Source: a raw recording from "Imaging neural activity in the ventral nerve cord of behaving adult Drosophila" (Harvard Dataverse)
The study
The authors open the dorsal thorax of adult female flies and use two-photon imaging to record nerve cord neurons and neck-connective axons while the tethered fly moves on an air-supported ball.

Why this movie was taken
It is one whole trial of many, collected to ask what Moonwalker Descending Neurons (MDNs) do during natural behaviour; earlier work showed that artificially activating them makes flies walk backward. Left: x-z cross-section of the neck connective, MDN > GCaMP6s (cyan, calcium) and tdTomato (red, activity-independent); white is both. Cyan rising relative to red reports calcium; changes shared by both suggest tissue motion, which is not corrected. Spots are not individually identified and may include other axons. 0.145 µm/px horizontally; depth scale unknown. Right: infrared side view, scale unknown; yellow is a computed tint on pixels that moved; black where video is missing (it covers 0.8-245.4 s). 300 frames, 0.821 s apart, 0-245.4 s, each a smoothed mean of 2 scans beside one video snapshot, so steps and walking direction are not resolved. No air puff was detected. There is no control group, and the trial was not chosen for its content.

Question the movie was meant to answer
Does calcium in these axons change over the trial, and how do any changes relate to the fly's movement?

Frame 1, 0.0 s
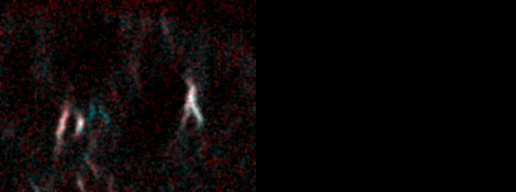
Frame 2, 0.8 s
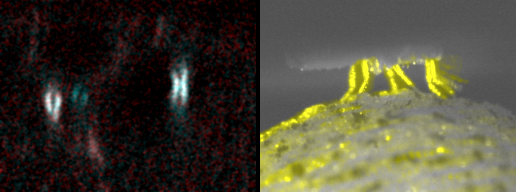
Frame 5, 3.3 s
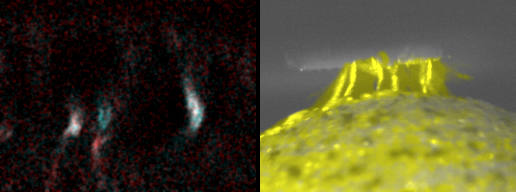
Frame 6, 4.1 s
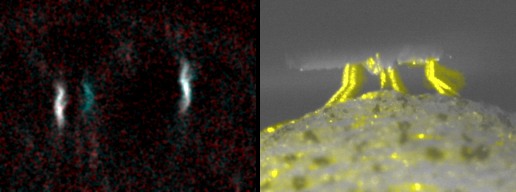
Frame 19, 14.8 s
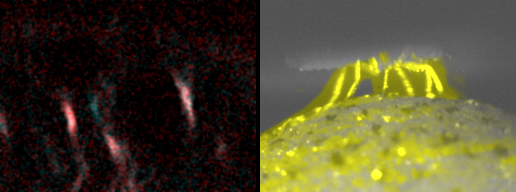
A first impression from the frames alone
MDN axon calcium fluctuates spontaneously and almost identically on the two sides. GCaMP6s relative to tdTomato swings over seconds in both groups together: low at 14.8 s, high at 20.5 s, low at 27.9 s, high at 34.5 s, very low at 76.3 s, GCaMP6s-rich at 91.1 s, low at 97.7 s, high at 146.9 and 168.3 s, low at 174.8 s. The earlier measurement gave a left-right correlation of 0.97, and position and spacing explained at most about 15% of the variance. Highs occur in both single (168.3 s) and doubled (146.9 s) profiles, and so do lows (80.4 and 69.8 s), so smear does not set the balance. Earlier work links MDNs by gap junctions, so coupling or a shared brain input could produce this. The background describes MDNs mainly through forced activation, so strong spontaneous bilateral activity without an air puff is the main positive result. Common-mode motion remains the chief rival.

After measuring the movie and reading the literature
Left and right backward-walking axons brighten together
In a tethered fly that was not air-puffed, calcium signal in the nerve fibres known for triggering backward walking rose and fell two- to four-fold over seconds, almost identically on the left and right, as the original paper already reported.

Moonwalker Descending Neurons run from the brain through the neck to the leg centres and, when artificially driven, make flies walk backward. The first reader saw calcium in two labelled axon groups swing together without an air puff. The observation holds. No GFP control exists, so its reading as calcium is strong but indirect.

After registration, the green/red ratio spans about 0.33-1.26 in one group and 0.36-1.47 in the other, and the sides correlate at 0.967 with zero lag. Removing position and shift leaves 0.960, removing slow trends 0.923. Time-shifted data never exceed 0.19; all 12 frames the reader named have the stated sign. The raw data were averaged over two scans, smoothed and clipped. That could hide short lags and distort fold sizes, but cannot create the result: profile width and ratio are unrelated (0.05), and unclipped frames give 0.952 and low-motion frames 0.953.

The effect appears in 4 of 4 trials from 3 of 3 flies (0.922-0.967). A deep labelled spot does not follow it in any trial. All 4 air puffs in a sister trial are followed by rises of 1.7 to 3.1 fold, more than random times give (p=0.0026). In another fly the ratio stays raised, slowly falling, through a stand of about 20 s with almost no tissue shift.

Some measurements go the other way. Motion terms explain 22% of variance here, more than the reader quoted, and 31% in fly1. Red correlates between sides (0.59) and with green, so some shared motion or leakage exists. In this movie the mid-image green spot also co-varies moderately with the two groups' green (0.50, 0.52), and spill-over does not explain it.

None of this is new. The source paper reports left-right MDN correlation of 0.93 in three flies, pools the sides for that reason, and links natural MDN events to brief backward walking. The proposed mechanism was not tested here. A 2026 preprint finds that stimulating one MDN makes a neighbour respond, and that this needs the Inx8 gap-junction protein. Coupling and shared brain input cannot be separated at 0.82 s per frame.

"Spontaneous" should not mean unrelated to behaviour: here calcium is higher when the ball moves less (-0.32). A wider claim about stopping fails. The ratio rose on entering a long stand in both such cases from two flies, but in only 11 of 25 in the third.

Verdict: observation confirmed, bilateral calcium well supported, mechanism untested, already in the source paper.

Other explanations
1. Tissue motion, focus or optical change common to both groups. For: ratio vs vertical shift r=0.38, vs frame shift 0.30; red A-B 0.59; spot C green 0.50/0.52 with A/B. Against: partial r 0.960, low-motion r 0.953, spot D flat, puff responses, fly1 signal in still tissue. About 5% as main cause; a minor contribution is likely.
2. Two-scan averaging or smear. Averaging doubles profiles but width vs ratio is 0.05. Averaging and smoothing could hide short lags and raise the correlation slightly; they cannot create a shared colour change. Under 1% as cause.
3. Display clipping or gamma. Unclipped frames give 0.952. Under 1%; clipping may distort fold sizes.
4. Bleaching or drift. May add to the slow decline; high-pass r is 0.923. Under 2%.
5. Common input instead of gap junctions: not separable here.
6. "Spontaneous" as unrelated to behaviour: not supported here; ratio vs ball movement r=-0.32, shifted range -0.17..0.19. In fly3 lag-0 values 0.12 and 0.03 lie inside their ranges.

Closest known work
Nearest: PMC6197219 (opened), the source of this movie: same line, MDN left-right r=0.93 in 3 flies during natural behaviour. Nothing is left as new in the finding; I add only a single-trial value and motion, clipping and puff checks.
PMC13001486 (opened; 2026 preprint): light-activating one MDN makes a neighbouring MDN respond synchronously in voltage; reduced by Inx8 or Hunchback knockdown. Same: MDN synchrony. Differs: stimulated, not free behaviour; supplies a mechanism.
PMC7710706 (passages opened): circuits downstream of activated MDNs; no native left-right activity in those passages.
PMC9605690 (passages opened): descending-neuron populations; backward walking too scarce to analyse; cites Sen 2017 for asymmetric MDN activity and turning.
PMC8298091 (passages opened): adult MDN and Pair1 are synaptically coupled, and Pair1 activation arrests forward walking; relevant to activity at stops, but no MDN recording during natural stops in those passages.
PMC6097840 (abstract only): larval MDN drives backward and inhibits forward crawling.

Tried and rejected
- Spill-over from A as the reason spot C follows weakly: rejected, mirror flank r=-0.06.
- Registration-free red mask, low-motion frames, unclipped frames: same answer.
- Side-specific signal: residual log(A/B) SD 0.113 against common SD 0.433, lag-1 autocorrelation 0.2; none convincing in the main movie. Fly1 has a slow residual (acf 0.62), unexplained.
- Lead/lag: peak at lag 0 in the main movie.
- Frozen video behind "still" periods: no identical consecutive frames.
- A general calcium-stillness rule: fails in fly3, 11 of 25 stands.

